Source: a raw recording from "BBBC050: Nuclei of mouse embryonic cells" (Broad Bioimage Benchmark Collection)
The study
The dataset is a benchmark for segmenting nuclei in 3D fluorescence time-lapses of 15 live early mouse embryos, imaged from the fertilized egg towards the blastocyst. Eleven carry histone H2B-mRFP1 and four H2B-mCherry; "train" and "test" name these sets, not treatments.

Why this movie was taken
It is one H2B-mRFP1 embryo of the collection, not chosen for a particular event. No treatment or stimulus is recorded. Grey is H2B-mRFP1, marking chromatin, including that of any polar bodies; cell outlines are not labelled. IX71 microscope, 20x oil lens; single panel. Each frame is a maximum projection of 51 planes 1.75 µm apart, so nuclei at different depths can overlap. Field 98 x 96 µm, 0.2 µm per pixel (enlarged 4x from 0.8 µm). The 11 frames are 8 h 20 min apart, from 0 to 83 h 20 min after imaging began (times inferred from file names and the 10 min acquisition interval); time from fertilization is unknown. Whole divisions and movements can fall between frames, so single nuclei cannot be tracked reliably. Light smoothing, fixed contrast with gamma 0.55; no registration or bleaching correction.

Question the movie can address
How do the number, size, shape, brightness and arrangement of the labelled nuclei compare between frames?

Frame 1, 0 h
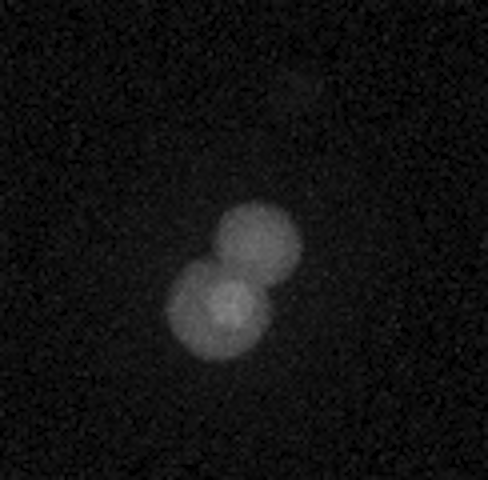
This is a fertilized mouse egg, still one cell, with its maternal and paternal genomes in two separate pronuclei. From other work, each pronucleus replicates its DNA as the two move to the egg centre. Their envelopes then break down, and the chromosomes enter the first mitosis without a fused zygotic nucleus forming. Cleavage divisions follow, without growth of the embryo, through compaction to a blastocyst with an outer trophectoderm and an inner cell mass. H2B-mRFP1 joins nucleosomes, so it reports where chromatin is and how condensed it is. The movie can therefore compare nuclear number, size and arrangement across roughly three and a half days, though not cell borders or fates.

The zygote is now in interphase: both pronuclei are round, smooth-edged and evenly filled, about 18 and 21 µm across, with no condensed chromosomes. They adjoin or overlap in projection, which suggests a fairly advanced pronuclear stage, although depth could hide a gap. The larger is usually paternal in mouse, but nothing here identifies it. The brighter disc of about 9 µm over the larger pronucleus is probably the second polar body's nucleus lying at another depth; chromatin concentrated inside the pronucleus is an alternative. H2B-mRFP1 is dim, perhaps because the reporter is still accumulating or the chromatin is spread through large volumes.

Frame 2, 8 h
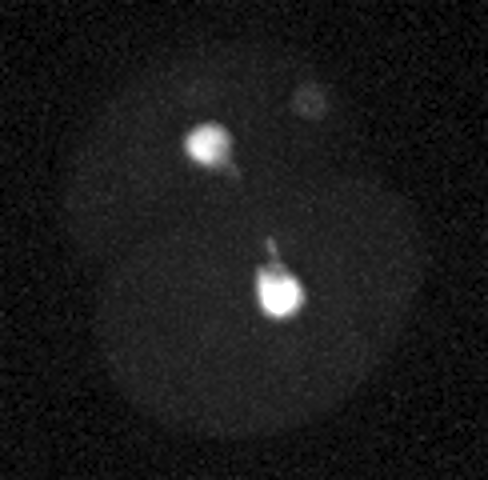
The embryo is completing its first cleavage: the two pronuclei have been replaced by two compact chromatin masses, each about 10 µm across and roughly 33 µm apart in projection. Faint H2B-mRFP1 in the cytoplasm, probably unincorporated reporter, reveals two lobes with notches between the masses, where the furrow divides the blastomeres. This fits telophase or very early two-cell interphase. The spindle has separated the sister chromatids and the nuclei are probably reforming; the strong H2B-mRFP1 reflects dense packing, perhaps plus reporter accumulated since 0 h.

Each mass trails a thin strand toward the other, with no visible join. These are probably lagging chromosome arms or the remains of a chromatin bridge; later missegregation cannot be inferred.

A dim, roughly 7 µm body at the embryo's margin, near a faint spot already present at 0 h, is a likely polar body. That leaves my earlier polar-body reading of the disc over the larger pronucleus uncertain, although a second body could now be hidden by overlap.

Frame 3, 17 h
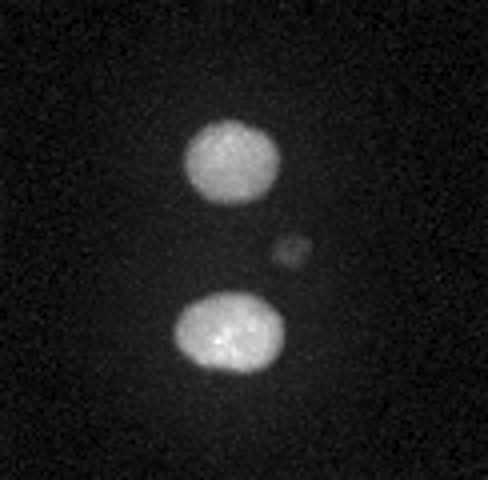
The embryo is now at the two-cell stage in interphase, with one nucleus per blastomere. The compact chromatin of the first division has decondensed and the nuclei have swollen from about 10 µm to roughly 19 × 17 and 22 × 16 µm, as import and chromatin unpacking would produce. H2B-mRFP1 is spread through smooth-edged nuclei and less intense per area than in the packed masses. The cytoplasmic haze has faded, perhaps because reporter entered the nuclei.

One nucleus is brighter and holds several small foci, possibly clustered pericentromeric heterochromatin; the other looks more even, so they may differ slightly in chromatin state, though depth could contribute. In other mouse embryos, this long cycle includes the major wave of zygotic genome activation, which this marker does not report.

The strands are gone and no micronucleus is visible, so they were probably absorbed into the nuclei, although a small fragment could be hidden. The dim probable polar body now lies between and beside the nuclei, plausibly near the cleavage plane; embryo rotation could explain its move.

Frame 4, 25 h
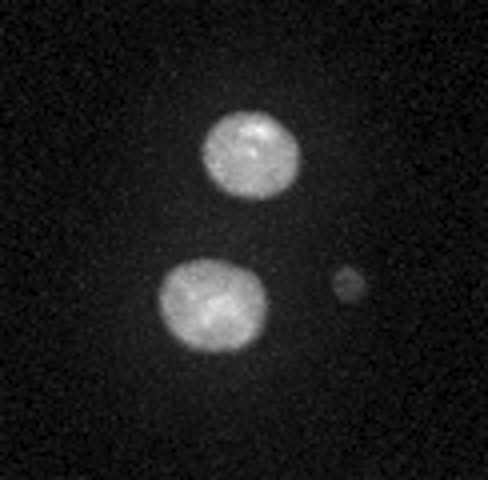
The embryo stays in the two-cell interphase: neither blastomere has entered mitosis, and each keeps one smooth-edged, decondensed nucleus. The nuclei still enlarge, but slowly: projected area grows by only about a tenth, to outlines of about 19 × 18 and 22 × 19 µm, after the roughly fourfold expansion that followed the first division. The larger nucleus looks rounder, through reshaping or tilting. The two-cell state has now lasted roughly 17 h, consistent with the longer second cycle of other mouse embryos, which coincides with major genome activation [PMC3329427]; there S phase is followed by a long G2. These nuclei are therefore probably in G2, although H2B-mRFP1 cannot confirm replication.

The previously even nucleus now has bright patches near one edge, while its formerly brighter sister has dimmed slightly and has broader central foci, so the two are now almost equal in mean H2B-mRFP1. This weakens my suggestion of a lasting chromatin difference between the blastomeres; shifting heterochromatin clusters or nuclear rotation could explain it.

The probable polar body remains dim and undivided. It lies farther to the side, and the axis joining the nuclei has tilted, suggesting rotation or independent drift.

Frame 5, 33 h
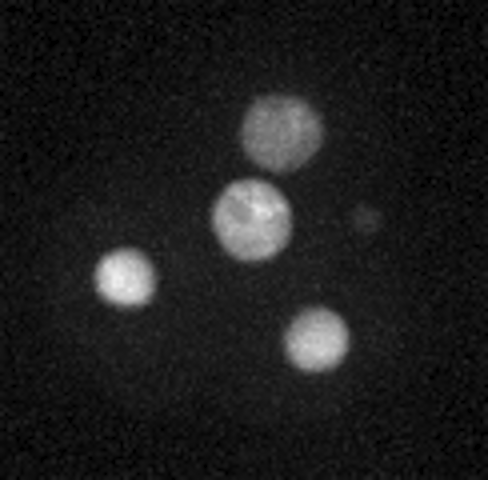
The embryo has passed through its second cleavage and is now at the four-cell stage, with four round, decondensed interphase nuclei. Both blastomeres therefore divided after 25 h, which supports my G2 reading, although the mitoses fell between frames.

The nuclei form two size classes, two about 16 µm across and two about 12–13 µm. The smaller pair is brighter, as expected if similar amounts of chromatin fill less volume. These are probably younger sisters still swelling after a later division, so the two blastomeres likely divided asynchronously, as is common in mouse. Parentage cannot be traced, and a real size difference remains possible.

One large nucleus has a pale area, roughly 4 µm wide, flanked by bright chromatin: probably a nucleolar precursor body with heterochromatin beside it. The other large nucleus is dimmer and blurrier, perhaps because it lies deeper. The probable polar body has faded, through depth, bleaching or degeneration.

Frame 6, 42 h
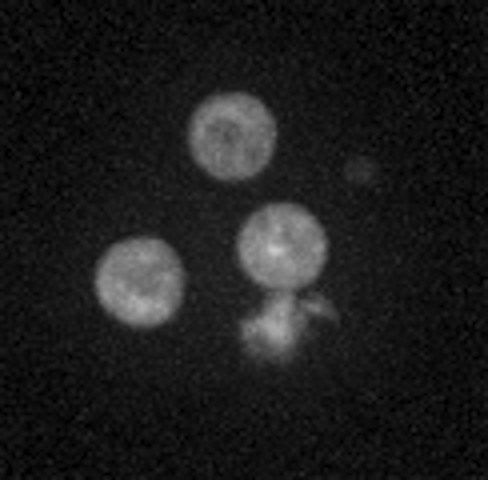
One blastomere has probably entered the third cleavage mitosis while the other three remain in interphase, so the embryo is still at the four-cell stage. One round nucleus has been replaced by an irregular, lobed chromatin mass, roughly 12 µm across, with a separate arm about 6–7 µm long beside it. This best fits prometaphase: the envelope has broken down and chromosomes are being gathered by the spindle, some not yet aligned. Blur from depth leaves abnormal segregation or nuclear fragmentation possible; the next frame may help.

The three interphase nuclei are now about 18 µm across and dimmer per area. At least one must come from the 12–13 µm pair, which supports my view that those nuclei were young and still swelling. The similar sizes fit a late interphase, probably S or G2. One has a pale centre, probably a nucleolar precursor body, and another a bright focus, probably heterochromatin. The probable polar body persists, dim and undivided.

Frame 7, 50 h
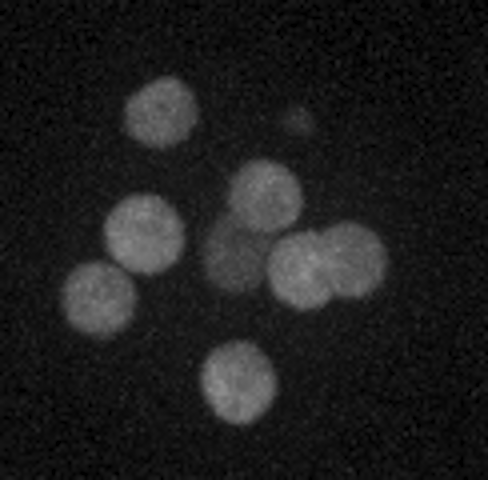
The embryo has completed its third cleavage and is now at the eight-cell stage, with eight smooth-edged, decondensed interphase nuclei, one of them dim and partly overlapped. The four-cell blastomere probably in mitosis at 42 h has therefore been followed by its three neighbours, though their divisions fell between frames. The normal count, with no visible fragment or micronucleus, supports my prometaphase reading and weakens the fragmentation alternative, although overlap could hide a small piece.

The nuclei are about 14–17 µm across, against 18 µm before mitosis. Cleavage divides a fixed cytoplasm, so smaller blastomeres should hold smaller nuclei; some may also still be swelling. H2B-mRFP1 is more even, with the earlier bright focus no longer distinct, and generally dimmer, perhaps through dilution among more nuclei or bleaching. The dimmest nucleus probably lies deeper.

In other mouse embryos, compaction and polarization occur at this stage, but nuclei alone cannot show them. The probable polar body persists, still undivided.

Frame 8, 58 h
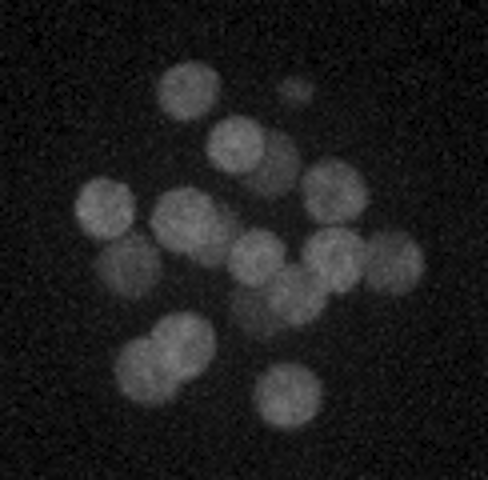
The embryo has completed its fourth cleavage and is now at the 16-cell stage: sixteen interphase nuclei can be counted, about four of them dim and partly overlapped. All eight blastomeres therefore divided within this interval, so their cycles remain loosely in step, although the mitoses themselves were not captured. No mitotic figure or fragment is visible, though overlap could hide a small one.

The nuclei are now about 11.5–13.5 µm across, against 14–17 µm before, so each holds roughly half the earlier volume. The whole cluster spans nearly the same area, which fits nuclei scaling with blastomeres cut from a fixed cytoplasm. H2B-mRFP1 is about a fifth dimmer per nucleus despite the smaller volumes, while the undivided probable polar body is no dimmer than before. Bleaching should dim both, so sharing a limited reporter supply among more chromatin is the likelier cause, though depth affects the comparison. The dimmest nuclei probably lie deeper.

In other mouse embryos, the first inner cells arise around this stage and are few at first, averaging below one and rising to about 1.5 before the next division [PMC4034423]; centrally projected nuclei here could lie above, below or inside. The gaps between nuclei do not show a cavity.

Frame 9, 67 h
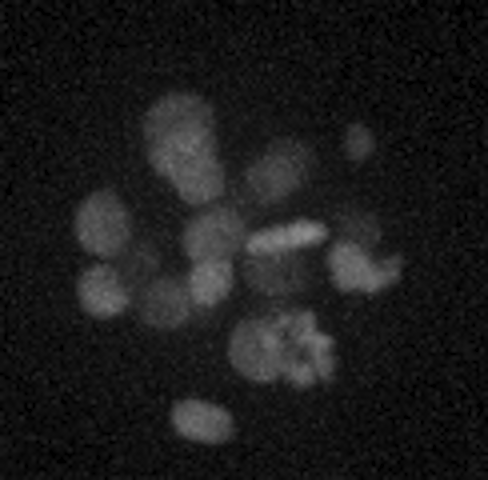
The embryo is entering its fifth cleavage, from 16 toward 32 cells, with blastomeres at different phases. Two cells are clearly in mitosis: one has a straight chromatin plate about 16 µm long and 5 µm thick, a metaphase plate seen edge-on, and another has a lumpy chromosome ring with a clear centre. The ring fits prometaphase, probably viewed along the spindle axis, with chromosomes arranged around the forming spindle. A third, irregular mass with a side arm is probably also prometaphase, though tilt or overlap could mimic it. H2B-mRFP1 is strongest in the plate, as tight packing predicts.

About 16–17 chromatin bodies can be distinguished, so most cells have probably not yet divided. Two compact nuclei, roughly 9–10 µm across, may be young daughters, but no sister pairing is clear. Several nuclei are now oval, including one at the margin about 12 × 8.5 µm, perhaps because outer cells are flattening; recent division or tilt could also explain this. No cavity can be inferred. The probable polar body remains undivided.

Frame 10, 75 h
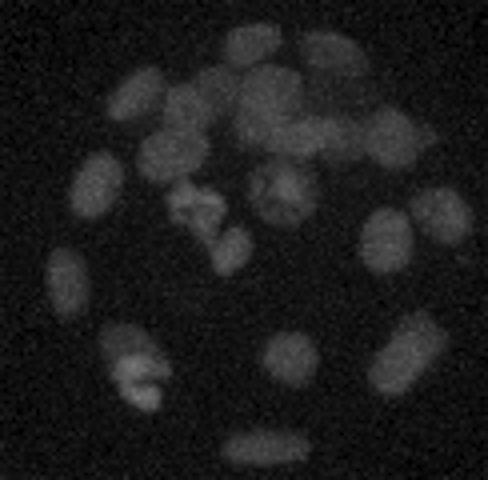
The embryo has probably become an early blastocyst, with fluid opening a cavity between its cells. The nuclei now span about 86 × 89 µm, against roughly 66 × 71 µm at 67 h. They outline a large, nearly nucleus-free region, with most of the others crowded toward one side. In other mouse embryos, trophectoderm pumps sodium inward, water follows, and tight junctions retain the fluid [PMC3162003]; the cavity pushes inner cells to one pole.

Several peripheral nuclei lie lengthwise along the margin, the most elongated about 17 × 7 µm, as expected if stretched trophectoderm is seen edge-on. This supports the flattening suggested at 67 h. The round nucleus within the empty region may be trophectoderm viewed face-on. The crowded side probably includes inner cell mass, though overlying trophectoderm cannot be separated.

About 25 chromatin bodies are distinguishable, so the fifth cleavage has advanced, with overlap hiding others. A bright, cleft mass at the margin is probably mitotic, perhaps prometaphase or early anaphase. Nearer the centre, a lobed chromatin body about 12 × 7 µm tapers toward a smaller compact one, and the two appear joined in projection. They could be sisters still linked by a chromatin bridge, one mitotic cell beside a neighbour, or a fragmenting, dying nucleus. The probable polar body is no longer clearly identifiable.

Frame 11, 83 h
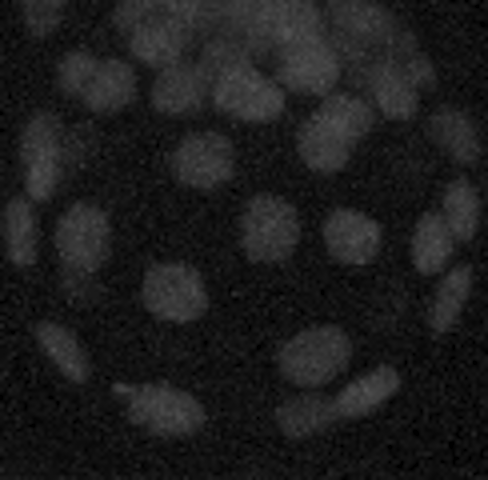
The blastocyst cavity has probably expanded: nuclei now span at least 96 × 88 µm. The crowded side is cut off by the field edge, so true size and nuclear number are underestimated. In other mouse blastocysts, continued ion pumping draws in fluid and stretches the trophectoderm. The thin marginal nuclei, about 14 × 6–7 µm, fit that wall seen edge-on, while the well-spaced rounder ones, 11–14 µm, are probably the same cell type face-on, above or below the cavity. Crowding at one side persists and probably includes inner cell mass.

At least 30 nuclei are distinguishable, against about 25, so more cells have divided; the fifth cleavage is probably nearly complete, and a few sixth divisions cannot be excluded. All clearly seen nuclei are in interphase. The cleft mass and the lobed body with its compact partner are gone, consistent with finished mitoses, although death and clearance of the lobed body remains possible.

H2B-mRFP1 has dimmed by about a third, probably mainly through dilution as cells divide: in another embryo of this dataset, condensed chromatin bodies that persist without dividing keep their brightness over the same hours while the dividing nuclei around them fade. A small point beside one marginal nucleus could be a bleb, micronucleus or debris. An isolated body cut off beyond the crowded side could be a nucleus or the polar body.

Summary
The embryo multiplies its genomes within a largely fixed cytoplasm, then builds a fluid-filled epithelial shell. H2B-mRFP1 follows chromatin packing through this sequence. At 0 h the zygote held two decondensed pronuclei; by 8 h the first cleavage had separated two compact chromatin masses. These decondensed and swelled into interphase nuclei, present at 17 and 25 h, consistent with the long second cycle in which other mouse embryos activate their genome [PMC3329427]. Four nuclei were present at 33 h. At 42 h one blastomere was probably in prometaphase while three remained in interphase; eight nuclei followed at 50 h and sixteen at 58 h. Blastomeres were clearly out of phase at 67 h, with metaphase and prometaphase figures among interphase nuclei. By 75 h the nuclei had spread around a probable cavity, and by 83 h flattened marginal nuclei and crowding at one side indicated a probable expanded blastocyst. In other embryos, trophectoderm ion pumping draws in the fluid [PMC3162003], which pushes inner cells to one pole.

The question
The movie answers this partly. Nuclear number is clear through 58 h: two pronuclei, then two, four, eight and sixteen nuclei. Later counts are minimum estimates, about 25 at 75 h and at least 30 at 83 h, because nuclei overlap and, at 83 h, leave the field on the crowded side. Interphase diameter falls from roughly 17–22 µm at two cells to 11.5–13.5 µm at sixteen. Shape changes are clear: condensed figures at 8 and 67 h, probably 42 h, and elongated marginal nuclei at 75–83 h. Arrangement shifts from a cluster to a ring with one crowded side. Brightness rises after 0 h, then falls about fourfold per nucleus from 42 to 83 h. Dilution by division is the likelier main cause: between 42 and 67 h the undivided probable polar body did not dim while nuclei lost about half their signal, and persistent condensed bodies in another embryo kept theirs. Condensation, depth and reporter supply still affect single nuclei.

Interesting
First, chromatin strands at 8 h were gone by 17 h, and later nuclear counts were normal. The embryo may have resolved lagging arms or a bridge without forming a micronucleus. The strands are clear, but correct segregation is unproven. Imaging anaphase every few minutes with centromere labels, then sequencing single blastomeres, would test it.

Second, nuclear diameter fell to 11.5–13.5 µm at sixteen cells, yet face-on nuclei at 83 h still measured 11–14 µm. Trophectoderm stretching may widen nuclei while their volume keeps falling. I am moderately confident in the flattening, less so in the cause. Measuring 3D volumes with a membrane marker, and blocking the sodium pump or puncturing the cavity, would test this.

Third, at 75 h a lobed chromatin body seemed joined to a smaller compact one, and at 83 h a small point lay beside a marginal nucleus. The pair could be bridged sisters, a mitotic cell beside a neighbour, or a dying nucleus; the point could be a bleb, a micronucleus or debris. Nothing links them, and confidence is low. Imaging every few minutes with lamina, DNA-damage and cell-death labels would distinguish these and show whether stretched nuclei rupture.

